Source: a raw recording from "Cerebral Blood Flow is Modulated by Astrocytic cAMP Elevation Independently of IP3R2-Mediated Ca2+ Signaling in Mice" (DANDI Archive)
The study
The authors ask whether a rise in astrocyte cAMP changes the diameter of brain blood vessels, and whether this needs calcium release through the IP3 receptor type 2 (IP3R2). Mouse cortical astrocytes express bPAC, a bacterial enzyme that makes cAMP under blue light, delivered by AAV.

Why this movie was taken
It is one of a set of recordings comparing IP3R2 wild-type and knockout mice given a light pulse; it was not chosen for what it shows. This mouse is an awake 15-week-old wild-type male. Somatosensory cortex is seen from above with a one-photon macroscope. Albumin-mScarlet labels blood plasma, so vessels are bright; cAMP and calcium are not imaged. Left: fluorescence at fixed contrast. Right: smoothed change from the first 14 s, -5% (black) to +5% (white), mid-grey for none. Bright lines along both walls mean widening, dark lines narrowing, one of each movement. Blue light is on from 14.2 to 15.2 s; its leak can dim all vessels. The clip runs 0 to 89.4 s, 0.6 s per frame (three raw frames averaged). Small sideways shifts and broad brightness changes were corrected; focus shifts may remain. Scale not recorded.

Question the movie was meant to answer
Does the diameter of surface vessels change after the blue-light pulse and, if so, in which vessels, in which direction, when and for how long?

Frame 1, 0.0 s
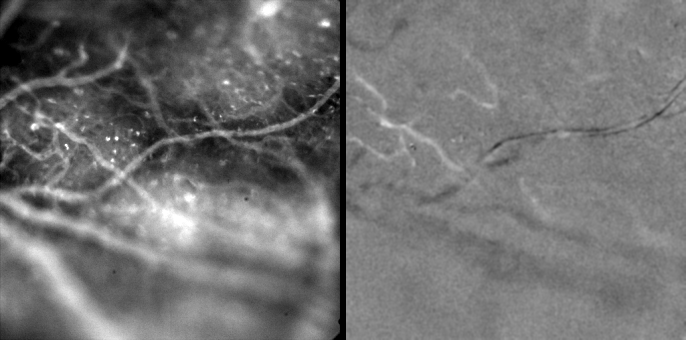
The surface vessels of the awake mouse's somatosensory cortex are already shifting before any light. Albumin-mScarlet fills the plasma, so the frame shows lumens: large trunks, a long vessel crossing the field, and finer winding branches. The vessel walls themselves, and the astrocytes, are unseen. In cortex generally, smooth muscle sets arteriole diameter, relaxing and contracting with neural activity, arousal and slow spontaneous vasomotion, while veins change less and more slowly. Astrocytes contact vessels through endfeet and the glia limitans and can release vasoactive signals. The blue pulse at 14.2 s should make bPAC raise astrocyte cAMP; this wild-type mouse keeps IP3R2, so calcium release from astrocyte stores remains available.

The long vessel is now narrower than its own pre-light average, with dark lines along both walls over much of its length, clearest in its distal part. This mobility suggests an arteriole. Nearer its bend the lines are uneven, so some movement probably contributes. Several thin branches instead brighten along their whole course, which could mean slight widening, more plasma relative to red cells, or a focus shift. The large trunks show only faint, diffuse dimming. Because no light has been given, these differences are spontaneous, and any later response must exceed them.

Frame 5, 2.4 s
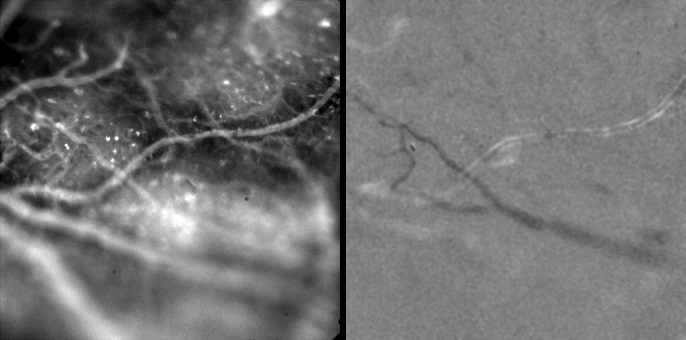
The long vessel, probably an arteriole, has relaxed on its own: the paired dark lines along its walls persist to about 1.2 s, turn mixed at 1.8 s with the distal end brightening first, and by 2.4 s are paired bright lines from the bend outward. The lumen has thus gone from narrower to wider than its pre-light average within about a second, probably as smooth muscle relaxes with vasomotion or a change in arousal.

The thin winding branches do something different. Their brightening moves along into the thicker vessel they join by 0.6 s, then a dimming follows the same route and reaches further along by 2.4 s. A signal filling the lumen and travelling from fine branches into a widening vessel suggests blood contents carried by flow: plasma-rich, then red-cell-rich blood draining through a venule. This favours the earlier plasma explanation over widening or focus. No light has been given, so both changes belong to the baseline.

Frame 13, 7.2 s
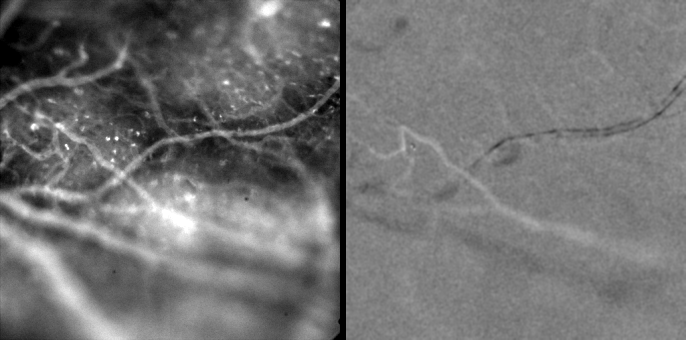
The probable arteriole tightens again, completing a spontaneous cycle. It stays wider than its pre-light average until 5.4 s, most clearly at 4.8 s (some tissue movement contaminates 4.2 s), then switches within about a second to paired dark wall lines that persist at 7.2 s. Narrow, wide and narrow again in roughly 6-7 s fits smooth-muscle vasomotion, known elsewhere at around 0.1 Hz, though arousal or movement of the awake mouse could also drive it. One of the large trunks brightens diffusely at 4.8-5.4 s and dims by 6.6 s, in step with the arteriole; it may share the arterial tone change, but its blurred walls leave focus or plasma content possible.

The draining venule runs on a different schedule. Its dark segment clears upstream first at 3.0 s; a faint new dimming enters at 5.4 s, then a brightening fills the fine branches at 6.6 s and extends downstream by 7.2 s. This strengthens the case for changing plasma content carried by flow rather than widening.

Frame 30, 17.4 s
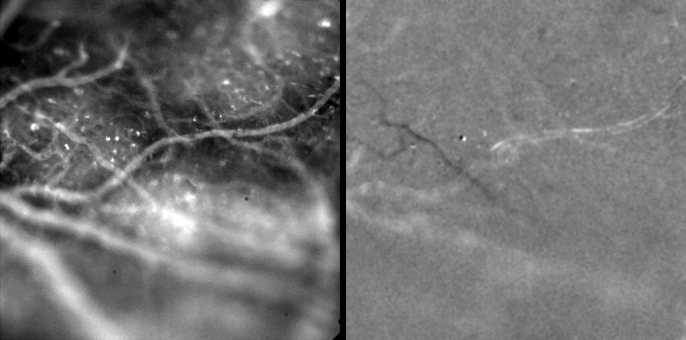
The probable arteriole keeps cycling through the light pulse, so a bPAC effect cannot yet be separated from its own rhythm. It is narrow at 7.2 s and about 5% wider than its pre-light average at 9.0 s. It is patchy and near average at 10.8-12.0 s, then narrow again at 13.8-14.4 s. By 15.6 s, after the pulse, paired bright wall lines return; they falter at 16.2 s, and at 17.4 s they again run outward from the bend. This widening, also about 5%, is no larger than those at 4.8 and 9.0 s and comes when smooth muscle was due to relax. An early contribution from astrocyte cAMP is possible, but only a widening that outlasts the usual few seconds would argue for it.

The large trunk brightens only along its distal part at 9.0 s, and along its whole length at 16.8-17.4 s, alongside arteriole widening. Scattered specks from 15.0 s suggest a small focus shift. The venule still alternates: bright at 12.0 s, dim at 13.8 s, bright at 15.0-15.6 s, dim at 17.4 s. Its changing plasma content shows no obvious break at the pulse.

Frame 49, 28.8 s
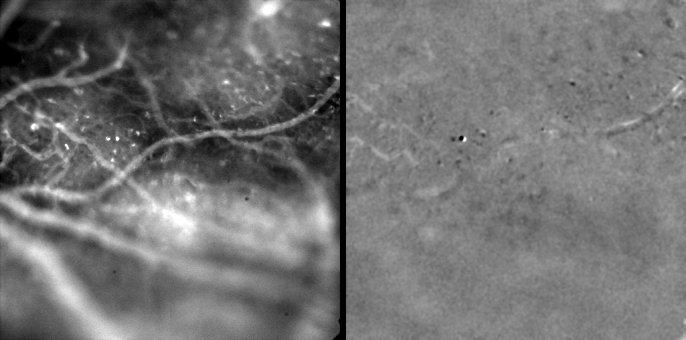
The probable arteriole keeps cycling in the 14 s after the pulse and shows no held widening. Its paired bright wall lines fade by 19.2 s, and by 20.4 s dark lines run along most of its length, about 3% below its pre-light width and some 6 s after the narrow phase at 14.4 s. At 21.6-22.2 s it is wide again by about 6%, the size of the largest pre-light swings, with the trunk brightening faintly alongside. Later swings are smaller, and at 27.0-28.8 s the walls are mostly one bright and one dark, which means displacement; paired specks across the tissue confirm that drift. Smooth muscle therefore seems to continue its own rhythm. The narrow phases are shallower than before the light, so astrocyte cAMP might be lifting mean diameter, but only by one or two percent, well within the spread of the pre-light swings.

The venule carries a strong plasma-rich stretch along its length at 19.2 s, gone by 21.0 s. Its alternation stays weak until about 25 s, then another strong stretch fills it at 26.4 s. A neighbouring winding branch brightens at 22.8-24.0 s, and again at 26.4-27.0 s together with the vessel beyond it, so both routes probably deliver plasma-rich blood and the quiet spell need not mean rerouting.

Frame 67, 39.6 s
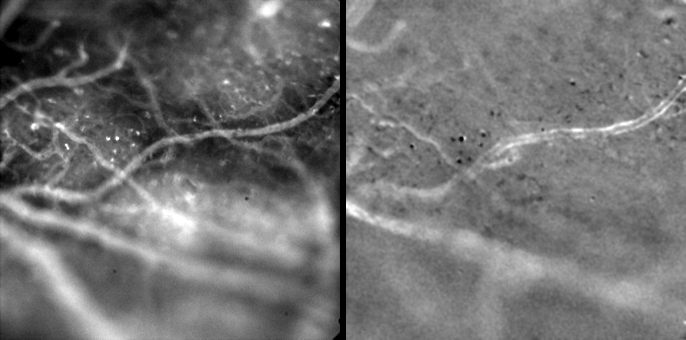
The arterial network dilates abruptly and together, starting about 23 s after the pulse. From 28.2 to 37.8 s the probable arteriole stays at or slightly above its pre-light width, with brief swings of up to 5-7%, often with one-sided wall brightening, and no narrow phase. At 38.4 s the tissue shifts suddenly, by only a few percent of the vessel's width, and the vessel widens with it: by about 6% at first and 12% at 39.6 s, roughly twice the earlier peaks, with strong paired bright lines from the bend to its distal end. Because both walls brighten, displacement cannot explain this. Its proximal segment widens by about 4%, and the neighbouring large trunk and a vessel at the field's corner brighten too. Smooth muscle probably relaxed across connected arteries, so the trunk is likely arterial. The tissue shift suggests that the mouse moved, and in awake mice brief body movements dilate arteries through local neural activity (PMC8802326). Delayed astrocyte cAMP signalling could still contribute; the duration will matter.

The venule carries another plasma-rich stretch at 32.4 s, which clears upstream by 34.2 s and lingers downstream. Its dim phase at 37.8 s and renewed upstream brightening at 39.6 s show that its alternation continues.

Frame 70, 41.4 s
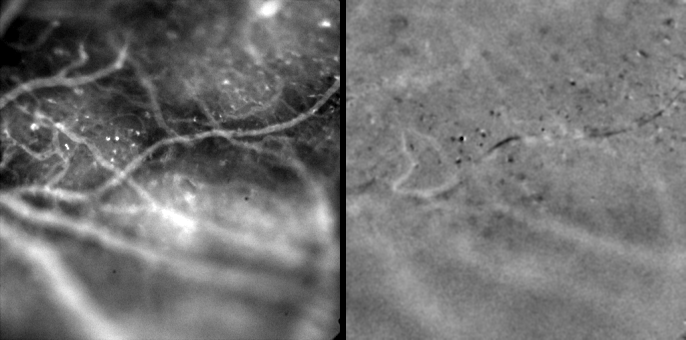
The arterial dilation ends almost as abruptly as it began. The probable arteriole is still about 11% wide at 40.2 s, but its paired bright wall lines collapse by 40.8 s. At 41.4 s dark lines lie along parts near the bend and distally, with the middle still slightly bright. The extra width is gone and narrowing is starting, about 3% below the pre-light width near the bend and distally, though one-sided lines leave some displacement possible. The trunk and corner vessel fade over the same second, supporting shared arterial tone, and the tissue settles back from its shift at 38.4 s. At no more than about 3 s, this event resembles arousal- or movement-linked relaxation and recovery more than sustained dilation driven by astrocyte cAMP.

The venule's plasma-rich stretch moves past the arteriole crossing at 40.2 s and lingers downstream after its upstream part clears. The winding branch then brightens at 40.8-41.4 s, with the vessel leading toward that crossing. One such sequence cannot show that the two routes take turns. The proximal arteriole widens and narrows with the rest of the vessel, so overlapping venous plasma is not needed to explain its brightening.

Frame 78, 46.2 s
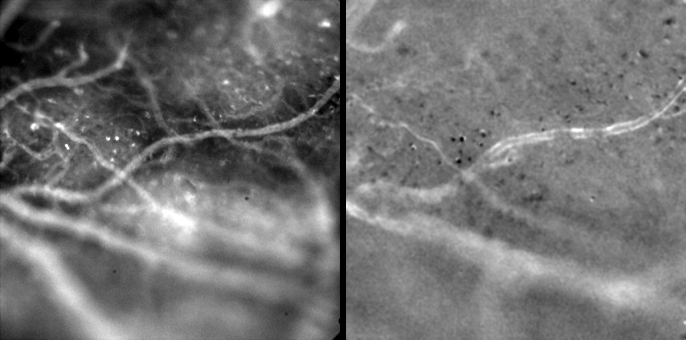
The arterial network relaxes together again, so the dilation at 39.6 s was not a one-off. The probable arteriole first finishes narrowing, reaching about 7% below its pre-light width at 42.6 s, as deep as any pre-light narrowing, with dark lines along its bend and distal walls through 43.2 s. Those lines break up at 43.8 s and the vessel hovers near its pre-light width. At 45.6 s the tissue shifts again and widening begins; by 46.2 s the vessel is about 12% wide, with strong paired bright lines from the bend to its distal end. The neighbouring trunk and the corner vessel brighten at the same time, supporting shared arterial tone, although the trunk's blurred walls hide its true width change. The gap of about 6.6 s resembles the pre-light rhythm, so vasomotion is possible, but a second tissue shift at onset points equally to movement of the mouse. Astrocyte cAMP might be strengthening these swings. The full narrow phase argues against a raised mean diameter.

The venule fills with plasma-rich blood at 42.6-43.2 s, clears upstream first by 43.8-44.4 s, and starts refilling at 45.0-45.6 s, so its alternation continues.

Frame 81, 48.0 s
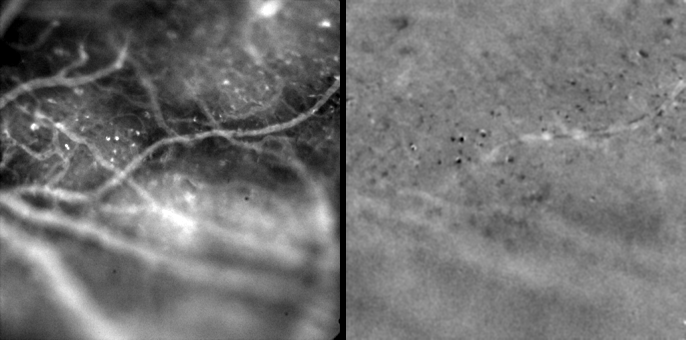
The arterial network regains tone, ending this second dilation within about 2-3 s, like the one at 39.6 s. The probable arteriole is still fully wide, by about 13%, at 46.8 s, then its paired bright wall lines break up by 47.4 s. At 48.0 s it is slightly narrower than its pre-light diameter near the bend and distally, with the middle stretch still near that diameter. The middle also lagged at 41.4 s, so smooth muscle there may recontract later, unless plasma in side branches that meet it there adds brightness. The corner vessel fades first, slightly weaker at 46.8 s, while the large trunk loses most of its brightening between 46.8 and 48.0 s. The tissue has settled back from its shift at 45.6 s. Two brief, similar swings, each opening with a tissue shift, suggest movement or arousal acting on vasomotor tone; astrocyte cAMP might increase their size, but no sustained dilation is seen.

The venule clears upstream by 46.8 s while its plasma-rich stretch lingers downstream. The winding branch then brightens briefly at 47.4 s, as it did at 41.4 s.

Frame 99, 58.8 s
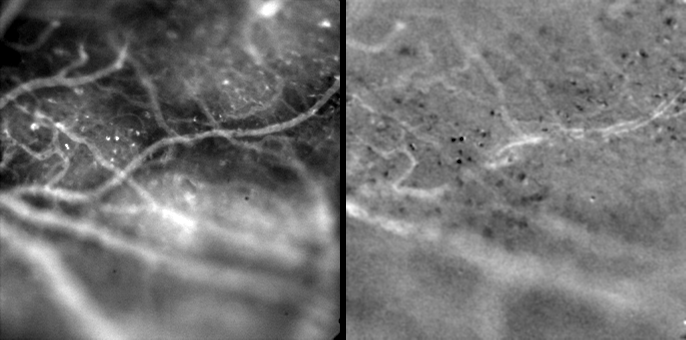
The arterial network begins a third large dilation, about 44 s after the pulse, after a smaller cycle. The probable arteriole first narrows to about 4% below its pre-light width at 48.6-49.2 s, with dark lines returning distally. It then widens to about 6% at 50.4 s, a swing of pre-light size, and stays within 3% of its pre-light width from 51.6 to 57.0 s, with only faint, patchy brightening. At 57.6 s the tissue shifts, and by 58.8 s the vessel is about 8% wide, most strongly around the bend, with paired bright lines running to its distal end. The large trunk and corner vessel brighten with it, again pointing to shared smooth-muscle relaxation. The small swing at 50.4 s fills the gap since 46.2 s, so the vessel keeps cycling every few seconds, irregularly and with very unequal size. The shift at onset again favours movement or arousal; astrocyte cAMP could still favour dilation, and duration is the test.

The venule carries plasma-rich blood at 49.8, 53.4-54.6 and 57.0 s, clearing between. The winding branch is brighter as the venule weakens at 55.2 and 58.8 s. Thin side branches meeting the arteriole also brighten, through widening or plasma content.

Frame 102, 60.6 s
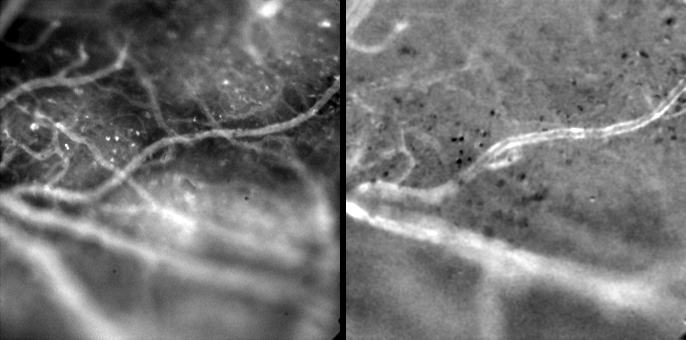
The arterial network keeps relaxing, and this third dilation becomes the strongest and most widespread so far. The probable arteriole widens from about 8% at 58.8 s to 12% at 59.4 s and 19% at 60.6 s, most around its bend. By 60.0-60.6 s its paired bright wall lines run almost unbroken to the distal end, while its proximal segment, the large trunk with a side branch, and the corner vessels brighten strongly; the proximal segment widens by about 6%. The other broad vessel beside the trunk, probably a vein, changes by only about 1%. This selectivity favours smooth-muscle relaxation across connected arteries over refocusing.

The tissue, shifted since 57.6 s, stays displaced by a few percent of the vessel's width until about 60 s. A longer bout of movement or arousal could therefore explain the larger dilation. Astrocyte cAMP signalling could also enlarge it, but the steep rise has lasted only about 2 s, so it is not yet a sustained dilation.

The thin side branch fades as the arteriole widens, so its earlier brightening was probably plasma content. The proximal segment's own widening means that venous overlap is not needed to explain its brightening.

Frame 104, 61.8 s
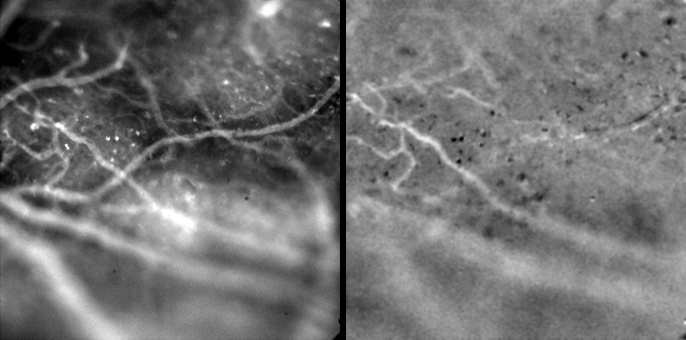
The arterial network regains tone quickly, ending its largest dilation so far. The probable arteriole's paired bright wall lines weaken at 61.2 s, when it is still about 11% wide; by 61.8 s only faint traces remain, with dark edges distally, and it is within about 3% of its pre-light diameter. The proximal segment, trunk side branch and corner vessels fade together, and the trunk keeps only a weak haze. The tissue settles over the same seconds. The rise and fall took about 4 s, with the vessel above half of its peak width for only about 2 s, so this is a larger version of the earlier swings and not a sustained astrocyte cAMP dilation. So rapid and shared a fall fits smooth muscle recontracting across connected arteries as movement or arousal ends; a drop in arterial pressure could contribute but was not recorded.

Plasma-rich blood enters the venule at 61.2 s and fills it beyond the arteriole crossing by 61.8 s. Earlier refills began as arteries dilated, so the cycles are not locked together. The winding branch brightens simultaneously, so the two routes do not strictly alternate.

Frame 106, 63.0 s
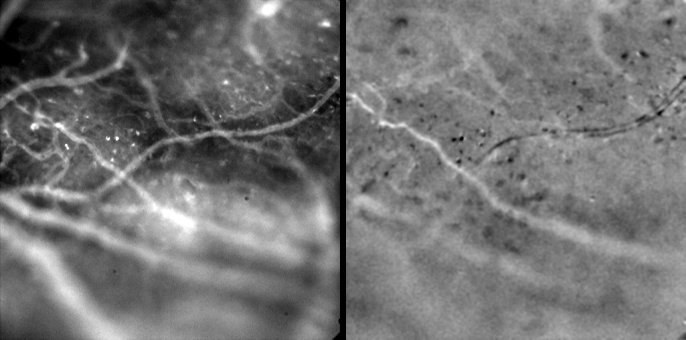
The probable arteriole does not stop at its pre-light diameter but narrows past it, so the largest dilation is followed by an undershoot. At 62.4 s dark wall lines have formed distally and near the bend while the middle stretch is still slightly wide. By 63.0 s paired dark lines run through the middle to the distal end. The middle stretch lags for a third time, so its smooth muscle probably recontracts later. The trunk's residual haze shrinks to patches, and steady tissue specks argue against drift. A full-length narrow phase 48 s after the pulse argues against a lasting rise in resting diameter from astrocyte cAMP, though larger swings remain possible.

The venule's plasma-rich stretch now extends well beyond the arteriole crossing, while the winding branch fades. A side branch near the arteriole's bend brightens at 62.4 s and fades by 63.0 s as the arteriole narrows, which fits passing plasma better than shared dilation.

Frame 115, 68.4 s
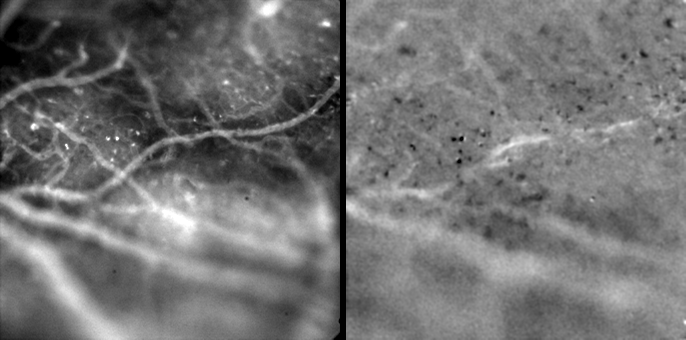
The arterial network recovers from its undershoot and begins another large dilation, about 53 s after the pulse. The probable arteriole stays about 4% narrow through 64.2 s, widens modestly to about 5% at 64.8-65.4 s, a swing of pre-light size, and returns to its pre-light diameter by 67.2 s. By 68.4 s strong bright lines flank its bend, which is about 11% wide, and extend more weakly beyond it, while the distal part lags at about 4%. The trunk brightens gradually from 64.8 s and more strongly by 68.4 s, together with the arteriole's proximal segment. A slight tissue shift at 67.8 s accompanies the onset, smaller than those before the earlier large dilations. Smooth muscle is probably relaxing again, about 8 s after the last large peak. This repetition fits irregular vasomotion or arousal; astrocyte cAMP could still enlarge the swings.

The venule stays plasma-rich unusually long, to 67.2 s with a dip at 66.6 s, then clears upstream by 68.4 s while its downstream stretch lingers. The preceding large dilation may have altered the blood reaching it.

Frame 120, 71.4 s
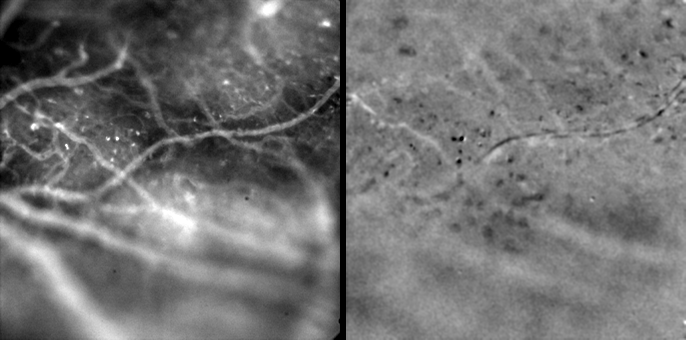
The fourth dilation completes and, like the third, tips into an undershoot. At 69.0 s the probable arteriole is widest, with bright wall lines reaching its distal end, and the large trunk brightens most. Both weaken at 69.6 s and fade sharply by 70.2 s. Dark lines then run from the bend through the middle by 70.8 s and are paired distally at 71.4 s, so smooth muscle has probably recontracted past its pre-light tone. Near the bend one edge is dark and the other bright, so some displacement is mixed in. The middle stretch shows no clear lag this time, which weakens my idea that it always recontracts later. A strong phase of only about 1-2 s, 55 s after the pulse, again looks like recurring vasomotion or arousal rather than sustained astrocyte cAMP dilation.

Plasma-rich blood refills the venule from 70.2 s, passes the arteriole crossing by 70.8 s, then fades just beyond it by 71.4 s. As at 61.2 s, this refill accompanies arterial narrowing.

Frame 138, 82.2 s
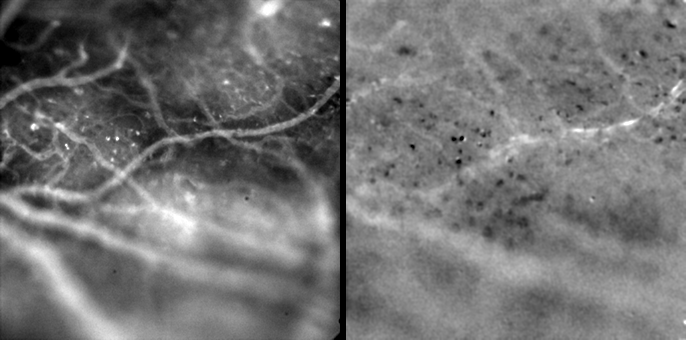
The arterial network goes through three more modest relaxations, no larger than those before the light. The probable arteriole swings from undershoot to about 6% wide at 73.2 s, with bright wall lines at its bend and distal part and a brighter trunk. It dips slightly below its pre-light width at 74.4 s, widens by about 5% at 76.2 s, then shows mixed, partly one-sided lines at 78.6-80.4 s, which leave displacement possible. At 82.2 s, 67 s after the pulse, bright lines again run from bend to distal end as it widens by about 6%, with the trunk and proximal segment brighter too, pointing to shared smooth-muscle relaxation. The narrow phases are shallow, at most about 3%. Part of the general brightness may be background bleaching, so widths are the safer guide. Uneven spacing between peaks still fits irregular vasomotion or arousal, and no held dilation appears.

The venule is plasma-rich at about 73.8, 76.8 (strongest) and 79.8 s, and weaker between, so its supply cycles roughly every 3 s, independently of the arteriole; it is nearly clear at the 82.2 s dilation. The winding branch is bright as the venule weakens at 75.0 s, but shows no strict alternation with it.

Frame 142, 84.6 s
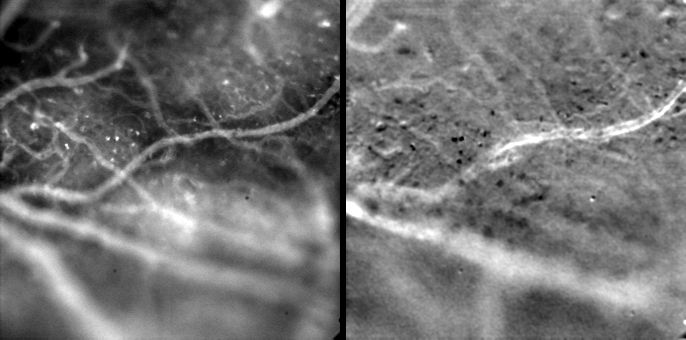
The arterial network relaxes again before it has fully regained tone, and this dilation rivals the strongest so far. The probable arteriole loses about half its extra width at 82.8 s but does not reach the dark-line narrow phase. It widens patchily at 83.4 s, then strong paired bright lines run from bend to distal end as it reaches about 11% at 84.0 s and 17% at 84.6 s. The large trunk with its side branch, the proximal segment and the corner vessel brighten over the same second, while the broad probable vein barely changes, so smooth muscle probably relaxes across connected arteries. Streaky tissue texture and stronger speck edges from 83.4 s reveal the largest tissue shift so far, starting just before the steep widening, which makes a movement- or arousal-linked cause more plausible. Astrocyte cAMP could still enlarge the swing 69 s after the pulse, but only its duration could suggest sustained dilation.

Plasma-rich blood fills the venule to the arteriole crossing at 83.4 s and fades by 84.6 s. The winding branch does not brighten with it, so this portion probably arrives through the venule's own fine branches.

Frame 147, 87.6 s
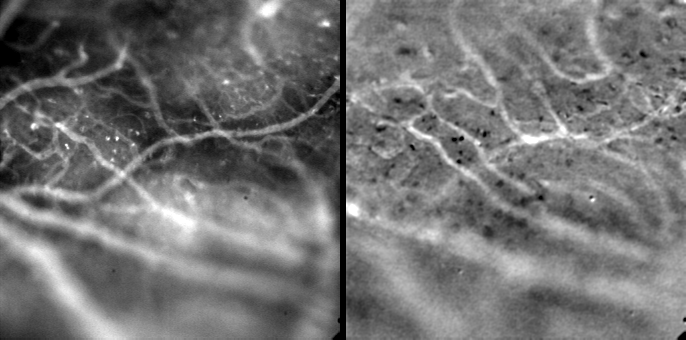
The arterial network reaches its largest dilation and holds it longer than before, then regains tone. The probable arteriole is widest at 85.2 s, by about 21%, and keeps paired bright wall lines from bend to distal end through 87.0 s, when it is still about 14% wide. It loses most of its extra width by 87.6 s, as the trunk and its side branch fade too. A strong phase of about 3-4 s exceeds the earlier peaks, but 72 s after the pulse there is still no sustained dilation from astrocyte cAMP. The tissue stays displaced throughout, by up to a tenth of the vessel's width, so a longer bout of movement or arousal fits better.

As the arteries tighten, the venule, the side branches near the arteriole and several vessels elsewhere brighten along their lengths at 87.6 s, with the tissue still shifted. Plasma-rich blood or slight passive venous filling after the arterial surge probably explains this. The arteriole's middle stays brightest where side branches meet it, so the "late recontraction" I inferred there may partly be plasma in those branches.

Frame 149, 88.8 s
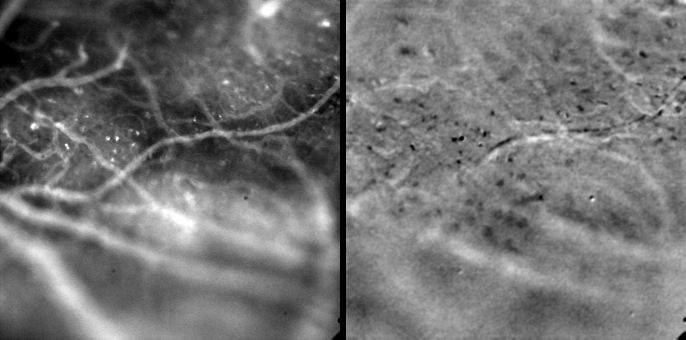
The arterial network finishes regaining tone, and the clip nears its end without a held dilation 73.6 s after the pulse ended. The probable arteriole loses its paired bright wall lines by 88.2 s. From the bend outward it then shows a dark upper edge and a brighter lower one through 88.8 s. It is close to its pre-light diameter near the bend and through the middle, about 6-7% narrower distally, and slightly displaced with the surrounding tissue. The trunk keeps only patches of brightening.

The venous brightening was brief and moved on. The venule clears upstream by 88.8 s while its downstream stretch stays bright to 88.2 s, then fades too, and a vessel elsewhere clears in the same sequence. This favours passing plasma-rich blood over the passive filling I offered at 87.6 s. The side branches near the arteriole fade within 0.6 s, along with the bright junctions where they meet it, while a curved vessel on its far side is still bright at 88.2 s. They therefore probably cross the arteriole and drain beyond it. That, with its fast and repeated width swings, supports arterial identity: in awake mice arteries are recognised by rapid dynamics and vasomotion (PMC7556878), while veins dilate slowly over tens of seconds (PMC8802326).

Overall, these frames show recurring brief swings, also present before the light; an effect of astrocyte cAMP on their size cannot be excluded.

